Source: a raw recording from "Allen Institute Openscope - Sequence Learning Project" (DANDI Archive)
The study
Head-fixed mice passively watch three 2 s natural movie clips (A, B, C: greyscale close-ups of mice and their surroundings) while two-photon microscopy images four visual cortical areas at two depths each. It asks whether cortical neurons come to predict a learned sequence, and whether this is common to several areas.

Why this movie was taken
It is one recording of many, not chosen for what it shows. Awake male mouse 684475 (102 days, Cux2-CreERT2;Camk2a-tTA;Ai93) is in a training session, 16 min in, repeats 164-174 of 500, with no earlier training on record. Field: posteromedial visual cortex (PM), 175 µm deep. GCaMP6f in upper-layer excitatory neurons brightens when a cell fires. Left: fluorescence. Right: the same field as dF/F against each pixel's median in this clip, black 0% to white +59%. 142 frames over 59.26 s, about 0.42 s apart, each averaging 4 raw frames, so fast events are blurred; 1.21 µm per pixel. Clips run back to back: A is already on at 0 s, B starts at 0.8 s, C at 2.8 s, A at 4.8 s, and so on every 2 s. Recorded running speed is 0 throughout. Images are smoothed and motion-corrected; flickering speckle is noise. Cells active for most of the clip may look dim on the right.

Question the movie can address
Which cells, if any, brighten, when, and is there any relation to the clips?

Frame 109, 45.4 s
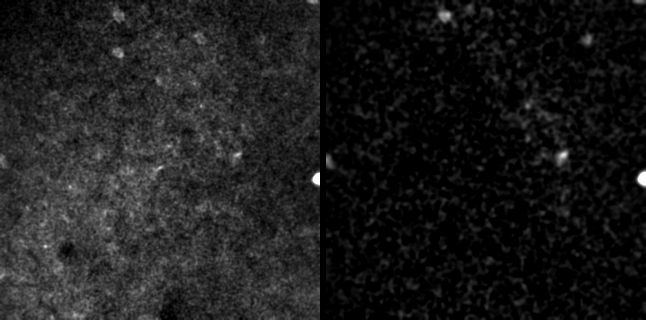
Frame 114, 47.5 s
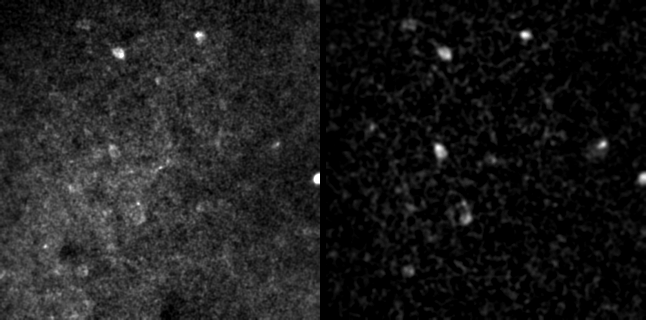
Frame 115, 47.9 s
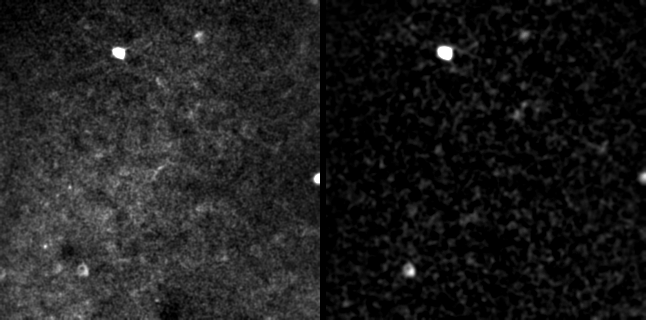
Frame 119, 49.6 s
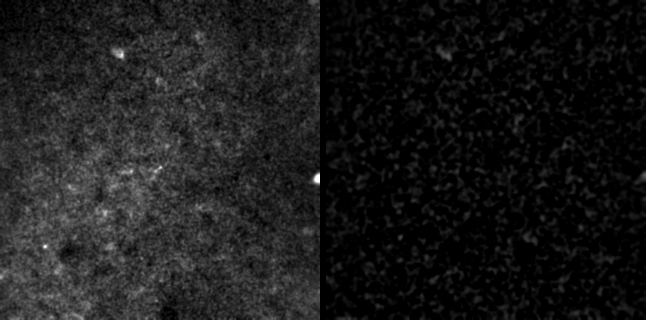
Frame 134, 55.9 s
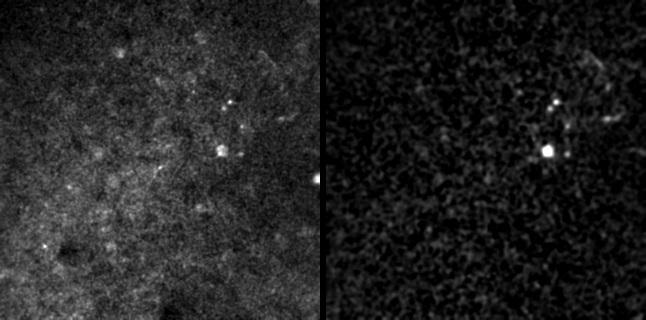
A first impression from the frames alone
A bright body with one process flares in B's late phase, in a cycle when the B-linked structures fail. At 50.4 s, 1.6 s into B, a compact source with one tapering process is intense, then gone by 51.7 s. It lies close to the outer elongated and curved segments that light with the B-linked puncta at 8.0, 20.2, 31.9 and 55.9 s. Yet in this same cycle the puncta stayed dark at 50.0 and 50.4 s. It could be an unrelated neuron firing once. It could also be a local calcium event confined to one branch of the B-linked arbor when the full event failed, which would mean B-related input reached one branch without the rest. The notes describe it only as a brief event not yet tied to B.

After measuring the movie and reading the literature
A neighbouring neuron fires; not a failed B-arbor
The bright body that flared at 50 s looks like a separate neuron: in three recordings of the same mouse it was active ten times, nine of them while the nearby structures that light with clip B were silent and once together with them, so a single branch of a failed B response is unlikely.

The first reader saw a compact body with one process flare at 50.4 s, beside structures that light with clip B, in a repeat where those structures stayed dark, and asked whether one branch of the B-linked arbor had fired alone.

What could not be tested comes first. No z-stack is available, so a join outside the plane is not excluded, and no nuclear ring was resolved, so calling the body a soma is an inference from shape and size. With three non-responding B windows in all, exclusivity is poorly tested.

The observation holds. The body rises from baseline to z 19 in one frame, 1.63 s into B, is z 10 in the next, and is gone about a second later. Motion, duplicate frames and global brightness do not explain it. The B structures respond in 8 of 10 repeats; the flare falls in one of the two failures and the body was silent in the other. Taken alone this movie looks exclusive, but Fisher p is 0.20.

The interpretation is not supported. Event and B map share no pixels, although one B segment comes within 1 px. The same field was recorded 5 and 6 days later in this mouse, and the same body reappears within 1-2 px. Over the three movies it is active ten times: nine with the B puncta silent, starting in A, B or C, and once together with them, at 24.0 s of rec_16014990. The B structures respond in 21 of 24 B windows, 19 times without the body. Joint frames number 2 against 2.2 expected by chance, whereas puncta and other B segments, the positive control, share 38 against 3.9 expected. The process follows the body and never lights in 42 frames with the puncta alone. Against this reading, body and puncta correlate at +0.35 in rec_16014990, through the one joint event.

The best account is an ordinary neighbouring neuron with sparse, irregular firing, as described for mouse V1 viewing natural images and movies (PMC7018721; PMC8397750). Branch-restricted calcium events are known (PMC6821494), but nothing here needs one. The apparent link to failure came from one event in a one-minute excerpt. All counts are from one mouse, one field and one cell; why the neuron fires and why the arbor sometimes fails are untested. The dataset record reports no cell-level result and no paper was found.

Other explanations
(1) Local calcium event in one branch of the B arbor while the rest failed: about 2%. For: 1 px from a B segment, one failed cycle. Against: no overlap; 9 of 10 body events outside arbor activity, including 6 starting in A or C; joint frames at chance. (2) The body is the arbor's soma, poorly coupled: about 2%. For: one joint event and r 0.35 in rec_16014990. Against: arbor without body in 19 of 21 responses. (3) Mutual exclusivity or suppression: about 2%. For: main movie 0 of 8 arbor windows with body. Against: Fisher p 0.20 for the main movie, 0.34 pooled; both active in the 22.9 s window of rec_16014990 and, 0.8 s apart, in the 52.8 s window of rec_16014974. With only 3 non-response windows the test has little power, so this is not shown rather than disproved. (4) Motion, duplicate or focus artefact: under 1%. (5) The separate neuron has some clip preference: open and compatible with the best explanation. Events start 4 in B, 5 in C, 1 in A, 0 in grey; for B, 4 of 10 against 28% of the time, p 0.30.

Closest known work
Nearest, PMC7018721 (passages read): natural images drive a small percentage of V1 neurons with trial-to-trial variability. Same: sparse, irregular single-cell firing. Differs: V1, flashed images. PMC8397750 (passages read): V1 neurons answer repeated movies with sparse time-precise episodes of variable gain. Same: a time-locked response in the B structures whose size varies between repeats. Differs: V1, cell bodies, over weeks. PMC6821494 (passages read): most dendritic transients coincide with global events; a putative independent branch event is shown in an L5 tuft. It is the mechanism the first reader proposed, not needed here. PMC6974354 (abstract only): high soma-tuft coupling in V1 L5. Left as new: nothing beyond one more sparsely firing neuron in PM.

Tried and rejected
Overlap: none. Same-unit and exclusivity tests: neither supported. Clip preference: no claim (10 events). A weak body signal at 35.7 s in clip A (template z 7.2) was not accepted because disc z is just 5.0; counting it would add an 11th event, outside B. The larger body ROI gave z about 4 in B windows of rec_16014974 (30.3, 42.0 s); at 42.4 s the image correlation with the event is -0.07 and the peak is displaced to y 88, x 281, so this is spill from the B segment and the core disc was used. The first process mask was only 7 px because the threshold cut it; redone with 93 px. The process reached z 3 in only 11 of 21 body frames, and not in the weaker events, as expected if its signal is dim (inference). Excerpting: the one-minute excerpt did create the apparent link with a failed cycle, since the main movie holds one body event; the two other excerpts removed it. Averaging 4 raw frames (0.42 s) hides order within a frame but cannot make separate-second events independent. Motion correction, smoothing and one optical plane cannot create the body, but can hide a 1-px contact or an out-of-plane join. A check failed on a syntax error.

